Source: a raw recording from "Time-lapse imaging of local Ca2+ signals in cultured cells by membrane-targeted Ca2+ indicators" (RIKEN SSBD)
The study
A collection of 2-min recordings of unstimulated dissociated rat cultures, made with Ca2+ indicators anchored to the plasma membrane (Lck) or to the cytosolic face of the ER (OER). One hippocampal and one cortical astrocyte were each recorded with both indicators, one after the other; a fifth recording shows a hippocampal neuron.

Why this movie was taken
It is the Lck-RCaMP2 recording of the cortical astrocyte, in a neuron-astrocyte mixed culture revived from frozen stock and co-transfected with OER-GCaMP6f (not shown; recorded separately, starting 4 min later). Lck-RCaMP2 brightens with Ca2+ just beneath the plasma membrane, but Ca2+ arriving from elsewhere is also detected, so a signal does not prove its source. No stimulus. 241 frames, about 0.5 s apart, 0 to 119.8 s; 0.263 µm/pixel, each panel 512 px (about 135 µm) wide. Left: grey fluorescence, fixed contrast, not bleach-corrected. Right: the same field as smoothed dF/F, black-red-yellow-white from 0.03 to 0.30, against a running median of about 40 s; amplitudes are understated, and decreases and slow changes do not show. Fine speckle is noise; small movements can also give spots. Background was subtracted; there is no motion correction.

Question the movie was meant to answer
Does Ca2+ near the plasma membrane change in an unstimulated cortical astrocyte, and if so where, when and over what extent?

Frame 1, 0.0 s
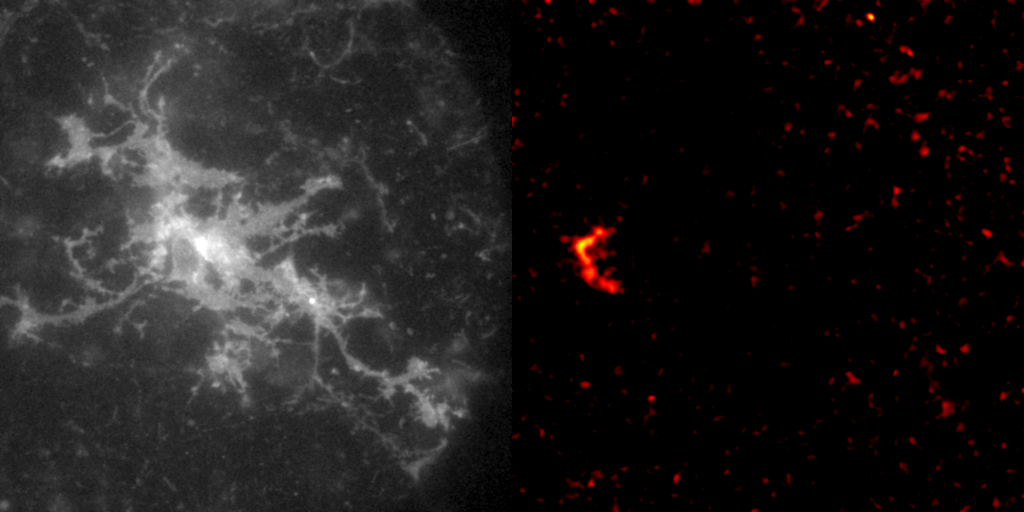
The astrocyte is already active in one place: a thin, hooked side process just beside the cell body carries raised Ca2+ near its membrane, over about 20 µm end to end (roughly 27 µm along its curve) and up into its short twigs. The rise began before recording started, so its origin is unseen. The soma, the thick branches and the other arbors show no comparable event, although a steady Ca2+ level would not appear in dF/F. The scattered specks, densest where the cell has little labelled membrane, are noise.

The Lck anchor puts RCaMP2 on the plasma membrane, so it outlines the whole cell: a bright centre, where membrane is probably stacked in depth, and branches ending in ragged, leaflet-like tufts. In other work, astrocyte processes raise Ca2+ independently of the soma, through entry across the plasma membrane, by IP3-receptor release from the ER downstream of G-protein-coupled receptors, or by release from mitochondria (PMC8533159). Pumps and exchangers then clear it. Thin processes have a high surface-to-volume ratio and little cytosol, which favours large local changes.

With neurons sharing the dish, "unstimulated" need not mean without input. The recording tests whether such events stay confined, spread or recur; this indicator alone cannot tell entry from release.

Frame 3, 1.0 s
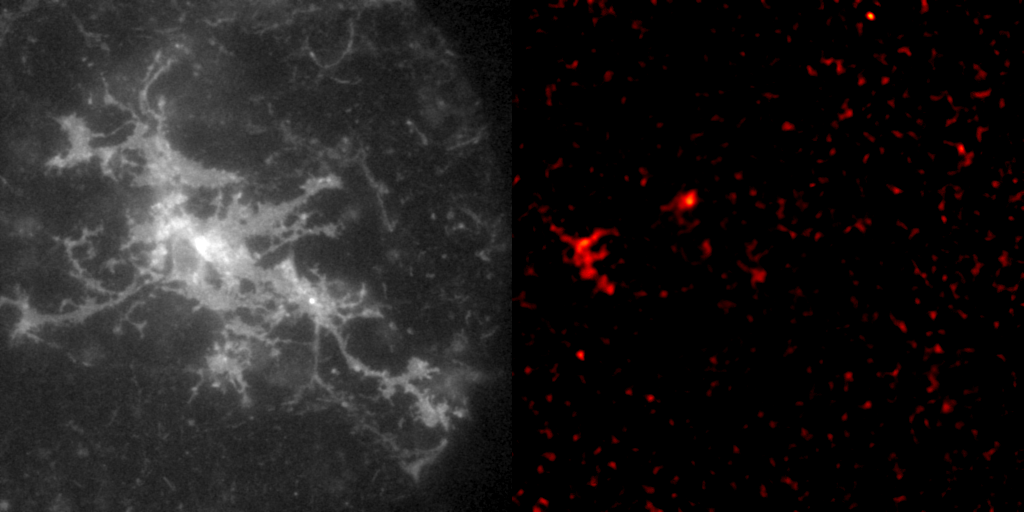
The astrocyte now has a second, apparently separate Ca2+ site: within half a second, Ca2+ near the membrane jumps in a patch a few micrometres wide where the cell body meets the thick upper branch. It persists to 1.0 s and gains a faint tail toward the first site. Roughly 25-30 µm of largely quiet membrane lies between them, so a continuous wave from the hooked process is unlikely. Two local sources, or a shared input from neighbouring neurons, fit better. The compact start would suit a cluster of release or entry channels opening together, but the indicator cannot say which.

In the hooked process, Ca2+ is already falling: its hottest stretch has dimmed, while the outer twigs still carry signal. Pumps and exchangers, together with diffusion into the twigs, are probably dispersing it.

A weak patch near the base of the lower branch persists across both new frames and may be a third rise, but it is still close to noise.

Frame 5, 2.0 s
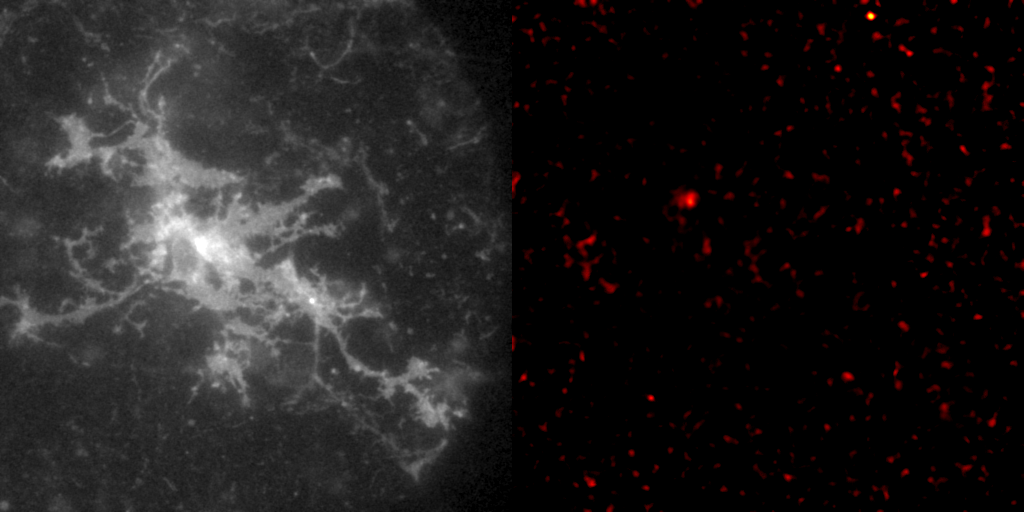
The astrocyte is clearing Ca2+ from the hooked process while the site at the base of the upper branch stays active. In the hooked process, the signal thins to a broken trace of the main shaft by 1.5 s and is close to noise at 2.0 s. The finest twigs mostly fade before the shaft, and no front moves on toward the soma. This weakens my earlier suggestion of diffusion into the twigs; removal in place fits better, probably by membrane pumps and exchangers, with uptake into the ER possible too. RCaMP2 must also release its Ca2+, so the true fall may be faster than it looks.

The branch-base site is now about 1.5 s old, slightly dimmer and still only a few micrometres wide. Ca2+ left to diffuse for that long should blur, so channels there are probably still supplying it, though buffering could also hold it local.

The possible third rise has broken up into noise and remains unconfirmed.

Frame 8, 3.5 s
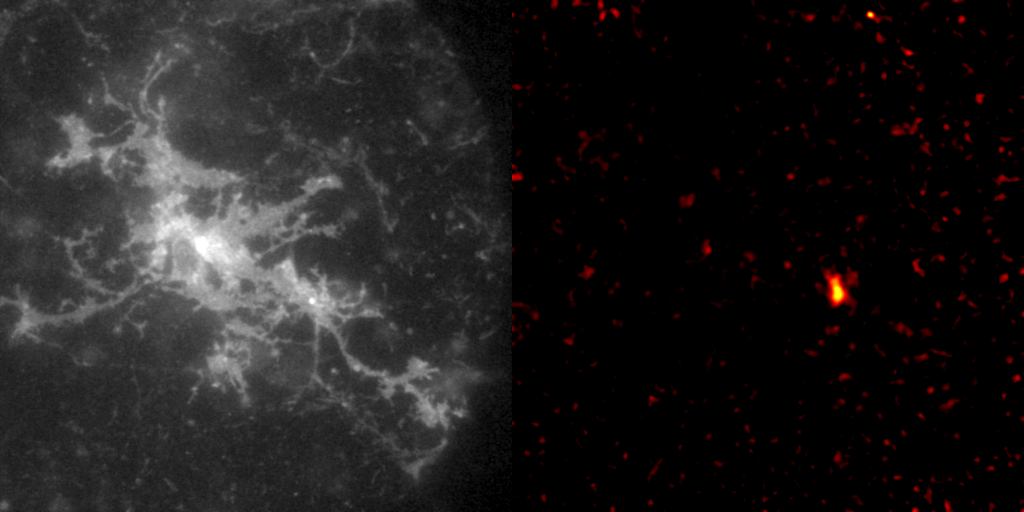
The astrocyte starts a new, stronger Ca2+ event at a third site: the knot on its lower branch where several short side processes arise. The knot is at noise level at 3.0 s and near the top of the scale at 3.5 s, so Ca2+ rose within one frame interval. The hot core is about 3 by 8 µm, with a weaker fringe that seems to reach into the short processes. Ca2+ from a single cluster of channels could diffuse that far in half a second, though several clusters opening together would also fit. Whether the Ca2+ came through entry or release stays open.

The site at the base of the upper branch dims sharply by 2.5 s and is almost at noise by 3.0 s, fading in place after about 2 s. Its supply has probably stopped, leaving clearance to win. It lies about 45 µm from the new site, with no front crossing the soma between them, which favours separate local sources, although a shared input acting at different delays is possible.

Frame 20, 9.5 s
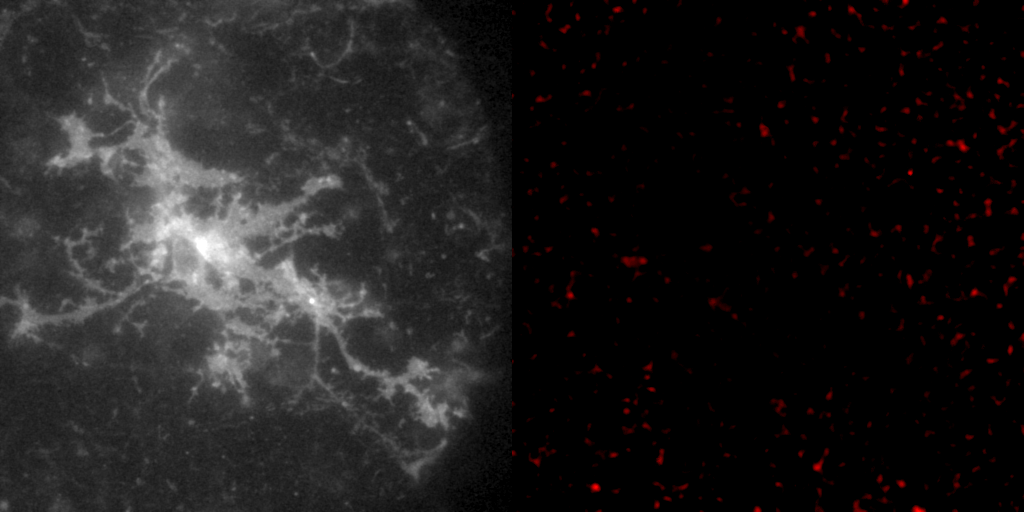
The astrocyte keeps the lower-branch event going for about 5 s, apparently in two pulses, without letting it become a cell-wide wave. By 4.0 s Ca2+ has filled a patch of about 10 by 14 µm, reaching into the short side processes and toward the soma. The whole patch weakens at 5.5 s, recovers to nearly its former strength at 6.5 s, then fades to noise by 9.5 s.

The second pulse reuses almost the same footprint, so the same channels were probably recruited again. Partial clearance followed by renewed IP3-receptor release could do this, but so could repeated entry. The brightest signal has shifted about 6 µm toward the soma, and that end remains strongest at 7.5 s. This favours several channel clusters over the single-cluster explanation. Buffering and clearance probably stop wider recruitment.

A separate, weaker rise of about 7 by 4 µm appears at 5.5 s where the left-hand branch leaves the soma, dims in place at 6.0 s and is gone by 6.5 s. It starts within one frame interval, some 45 µm from the knot across quiet soma, so it is probably another local source, although it is small and brief.

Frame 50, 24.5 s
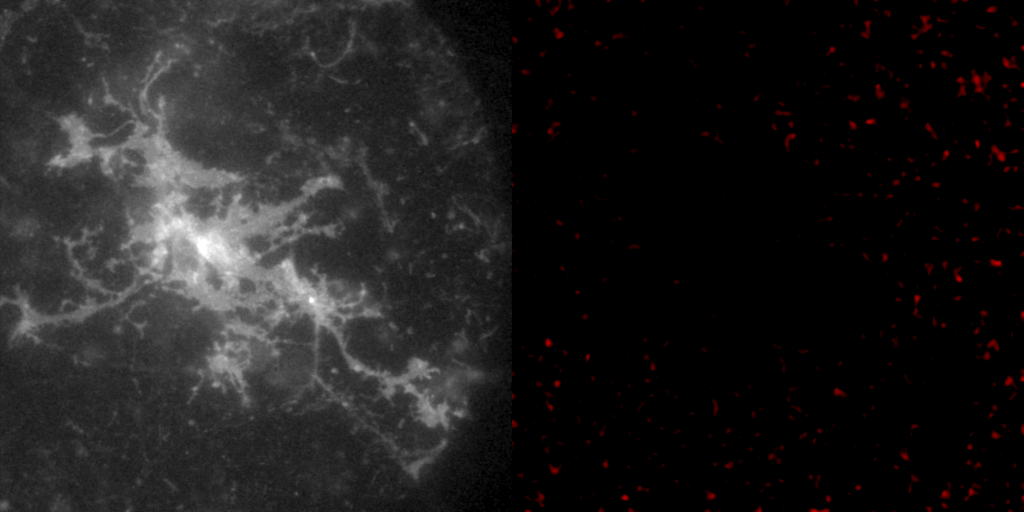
The astrocyte fires two more sites farther out on the lower branch, then makes a fainter rise in its thick upper branch before going quiet. At 12.0 s Ca2+ near the membrane is high in the upturned end of a short side process, about 10 µm from the lower-branch knot, with a weaker tail toward the knot. It fades in place by about 14 s. At 15.0 s one lobe of the branch's distal tuft, some 24 µm farther away, rises over about 9 by 7 µm within one frame interval and is near noise by 16.0 s. Both also brighten in the raw fluorescence without obvious displacement, so movement is an unlikely cause.

Knot, twig and tuft have now fired in outward order, but seconds apart and with the strand between them quiet. Separate sources, each small enough for a modest entry or release to raise Ca2+ steeply, fit better than a wave.

From 17.0 to 18.5 s weak patches appear on the thick upper branch, one within about 4 µm of the base site active at 0.5 s. That site can apparently be reused, and thick branches are not always silent.

No clear event follows in this cell to 24.5 s. A patch at 24.0 s beyond the arbor, close to one at 10.5 s, is probably another cell.

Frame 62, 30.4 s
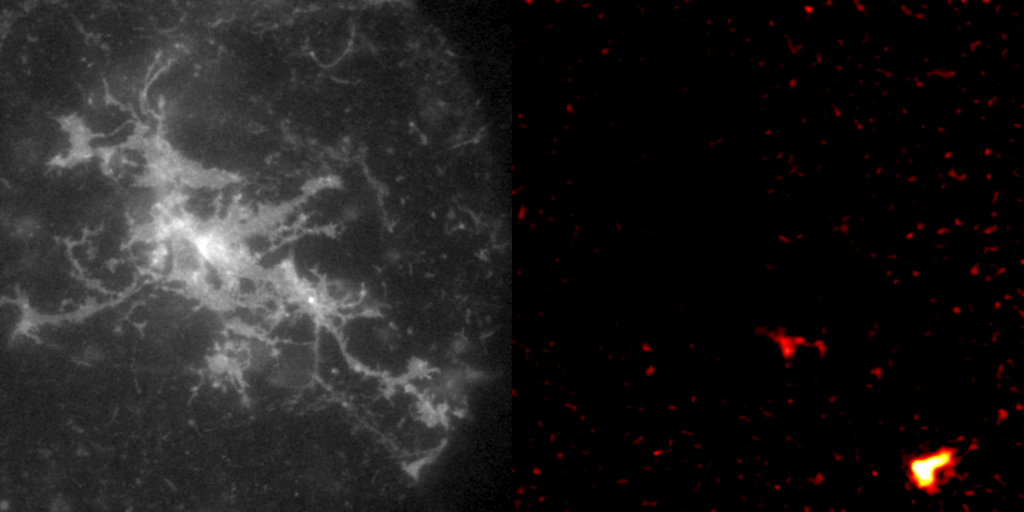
The astrocyte ends its quiet spell with Ca2+ rises at three separate sites within about 1.5 s. The first is the thin side process reaching out from the soma between the upper and lower branches: its outer half is active over about 11 by 6 µm at 29.0 s, already weaker at 29.5 s and near noise by 30.4 s. At 29.5 s Ca2+ rises in fine processes beside the tuft near the soma, about 30 µm away. By 30.4 s the triangular far tip of the lower branch, at noise level at 29.5 s, is at the top of the scale over about 10 by 15 µm. The tip also brightens in the raw fluorescence without obvious displacement, so movement is an unlikely cause.

The soma and intervening branches stay quiet, so a travelling wave is unlikely. The clustering after a lull hints at shared input, perhaps neuronal transmitter, but chance coincidence is possible. Beside the tuft, the signal weakens while lengthening somewhat along the processes. Diffusion fits this, as would brief recruitment of neighbouring channels.

A flash lasting from 26.0 to 27.0 s, cut off by the field edge, lies beyond the main arbor and may belong to another cell.

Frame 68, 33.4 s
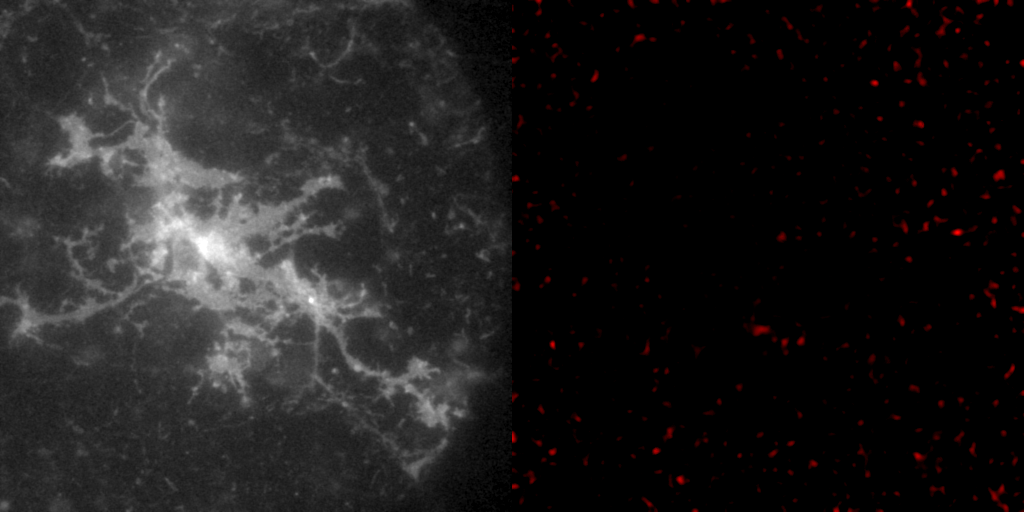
The astrocyte renews the Ca2+ rise beside the tuft, then clears both active sites. At 30.9 s the fine processes by the tuft brighten again, with the strongest signal now about 12 µm toward the soma, at their near end, and the active stretch reaching roughly 25 µm. Diffusion alone would dilute Ca2+ as it spread, so my earlier diffusion reading is unlikely. New channels probably opened there, either recruited by Ca2+ from the first stretch or driven independently. The signal then fades over the same footprint, to a trace by 33.4 s.

The lower-branch tip stays near the top of the scale at 30.9 s, edging only about 3 µm up its connecting strand, and is near noise by 32.4 s. The adjoining tuft stays quiet, so its event remains local too. The tip clears sooner despite its stronger rise. Its supply may have stopped earlier, or its thin membrane sheet may extrude Ca2+ faster. Source remains unresolved at both sites.

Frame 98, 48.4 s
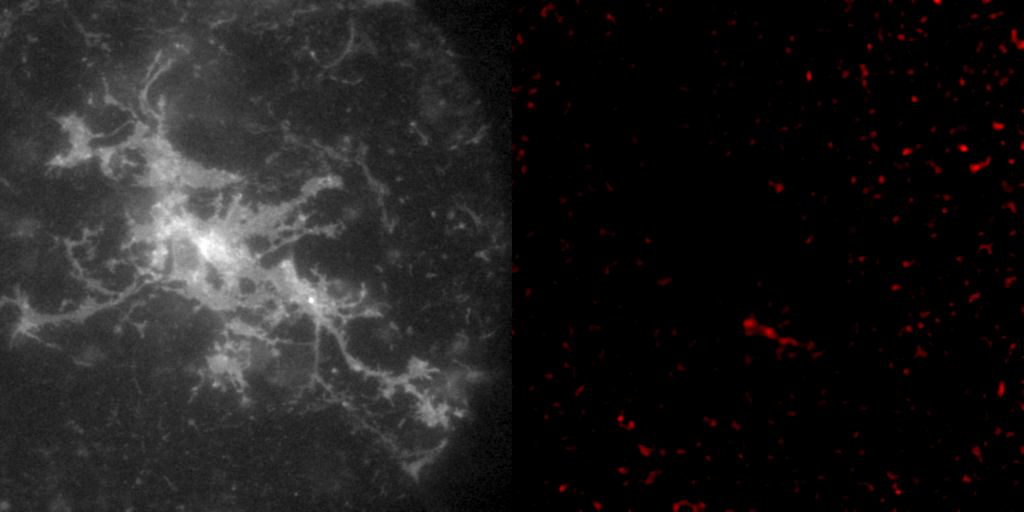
The astrocyte stays quiet until about 41 s, then fires four sites in turn. At 41.4-41.9 s Ca2+ near the membrane rises weakly over about 16 by 12 µm of the broad base of the lower branch, between soma and knot, and fades by about 43 s. At 43.9 s the outer part of the hooked process, active at the start of the recording, rises again; its strongest point moves about 8 µm down the shaft by 44.4 s and the signal is near noise at 45.9 s. A small side process enclosed by the hook then flashes over about 6 by 4 µm at 46.4 s.

Also at 46.4 s, the fine processes beside the tuft start in a spot about 6 by 4 µm, at the place where the 29.5 s event began. By 47.9 s the signal runs along about 18 µm and is strongest nearer the soma, and by 48.4 s it is fading. Ca2+ thus spread somaward over roughly 10 µm in 1.5 s, as in the earlier event there. A repeated start point and direction favour a fixed arrangement of channels, perhaps IP3 receptors with refilled stores, or a synapse at the starting end; repeated entry would look the same. The lower tip stays quiet, so the two need not share a trigger.

A faint patch on the upper branch near 45 s lasts about 1.5 s.

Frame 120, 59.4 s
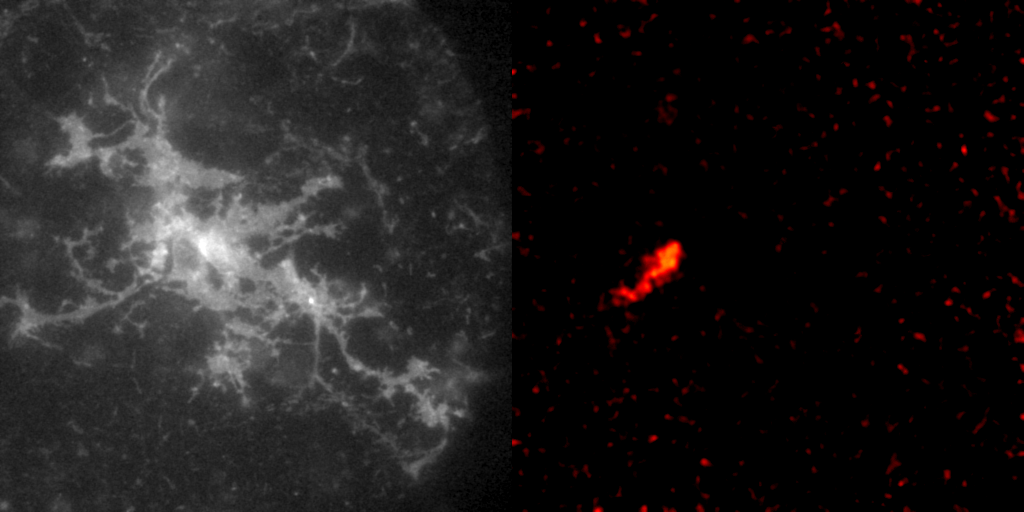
The astrocyte enters a busier spell, reusing old sites and then opening a large one at the base of its left-hand branch. Next to the knot, a 5-9 µm patch rises at 53.9 s; the twig active at 12.0 s, about 10 µm away, follows weakly from 55.4 s, as slow spread or separate firing. The side process inside the hook also flashes again at 55.4 s. Beside the tuft, Ca2+ restarts at 56.4 s at the same end as before, and by 57.4 s covers about 21 µm and is strongest toward the soma. A gap of about 8 s since its last signal suggests only a short refractory period, although repeated synaptic drive or entry would also fit.

At 58.9 s Ca2+ rises over about 12 µm of the left branch near its base. By 59.4 s the active stretch is about 25 µm long and strongest on the soma's flank, where raw fluorescence also brightens. The somatic end therefore rose later than the branch. A front crossing some 14 µm in half a second fits Ca2+-induced recruitment of channels, because dilution would not leave the new end strongest; a second source at the flank is possible. The soma's centre stays quiet; its larger volume may dilute incoming Ca2+. The tuft site is near noise by then, with no visible bridge between them.

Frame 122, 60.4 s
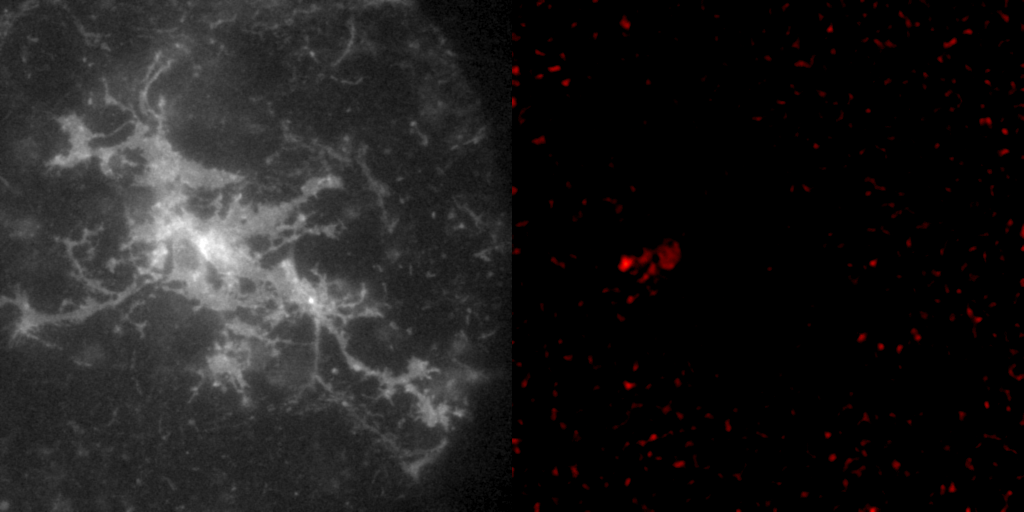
The astrocyte clears Ca2+ from the base of the left-hand branch within a second, while a fine side process on the same flank of the soma becomes active. The signal falls sharply by 59.9 s. The branchward end then almost vanishes, while the broader somatic end keeps a weak trace at 60.4 s. The branchward end rose half a second earlier, so clearing first may simply reflect its head start; a thinner process with a higher surface-to-volume ratio would also extrude faster.

As the main patch fades, a faint extension appears at 59.9 s, pointing away from the soma. By 60.4 s its outer end, about 12 µm from the somatic end, is the strongest point, in a spot roughly 4 µm wide. This outward order could mean that Ca2+ from the first patch recruited channels in the side process. However, the same spot flashed at 46.4 and 55.4 s with no event at the branch base, so it can fire by itself and an independent rise is at least as likely. Passive diffusion alone would be unlikely to leave the far end strongest. The soma's centre stays quiet, so any spread is confined to one flank.

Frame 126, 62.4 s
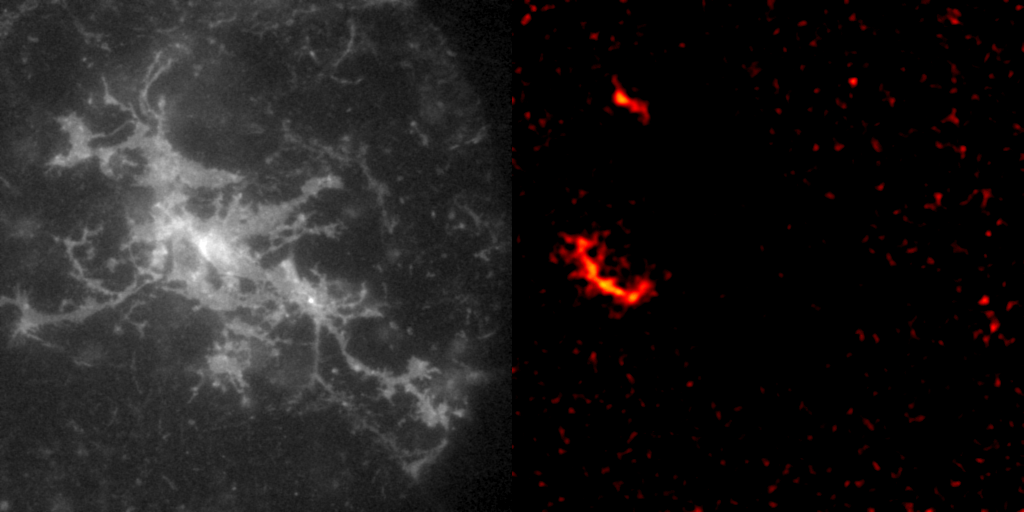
The astrocyte fires the hooked process again, more extensively than at the start of the recording or near 44 s, while a fine twig off the upper branch starts its own event. Faint, flickering Ca2+ rises come first: the side-process spot dims at 60.9 s but persists, outer twigs about 9 µm farther out show weak signal at 61.4 s, and part of the hook's shaft follows at 61.9 s. By 62.4 s roughly 35 µm of hook, measured along its curve, is bright down to its somatic end, while the earlier spot has nearly vanished. Weak local releases or entries may have summed until neighbouring channels opened together, as in Ca2+-induced recruitment. The patchy order gives little support to outward spread from the branch base; a new input to the whole hook would also fit.

The upper twig rises in a spot about 4 µm wide at 60.9 s, dips, then recovers and extends to about 15 µm by 61.9 s. Dilution alone would not restore its brightness, so supply there was probably renewed. Quiet membrane separates it from the hook by over 30 µm, which favours separate sources or shared input.

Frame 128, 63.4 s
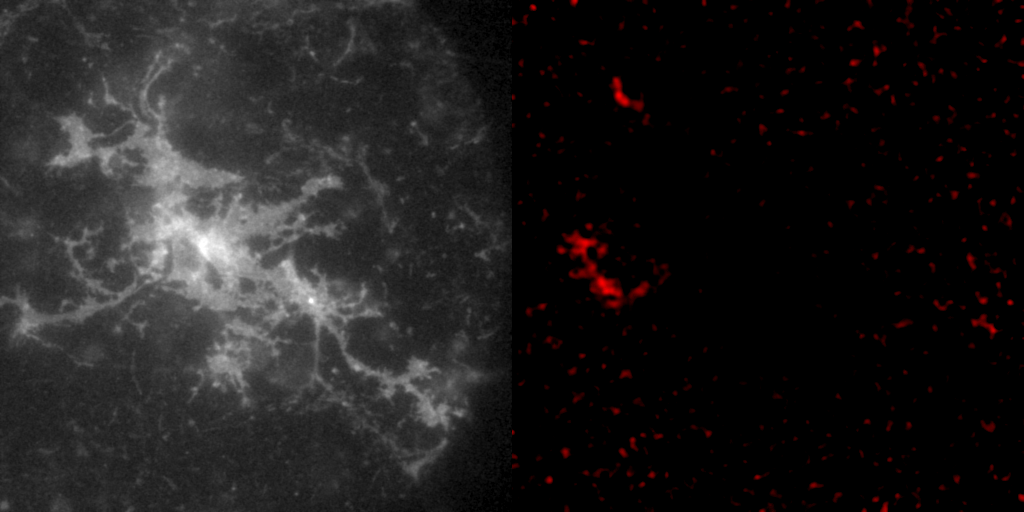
The astrocyte is now clearing Ca2+ from both the hooked process and the upper twig, without either event invading the soma or the thick upper branch. The hook dims along its whole length within half a second of its strong rise at 62.4 s, and by 63.4 s it is a broken, weaker trace. Such broad dimming in place suggests that channels along the process shut at about the same time, leaving pumps, exchangers and perhaps ER uptake to dominate.

The order of loss differs from the first hook event: the somatic end, among the strongest points at 62.4 s, fades most, while the mid-shaft and outer twigs persist. In the upper twig, the part nearest the parent branch likewise fades before the outer part. Ca2+ may drain into the larger cytosol at those ends, or supply may last longer farther out. My surface-to-volume explanation for the left branch therefore does not predict clearance everywhere; local supply probably matters too.

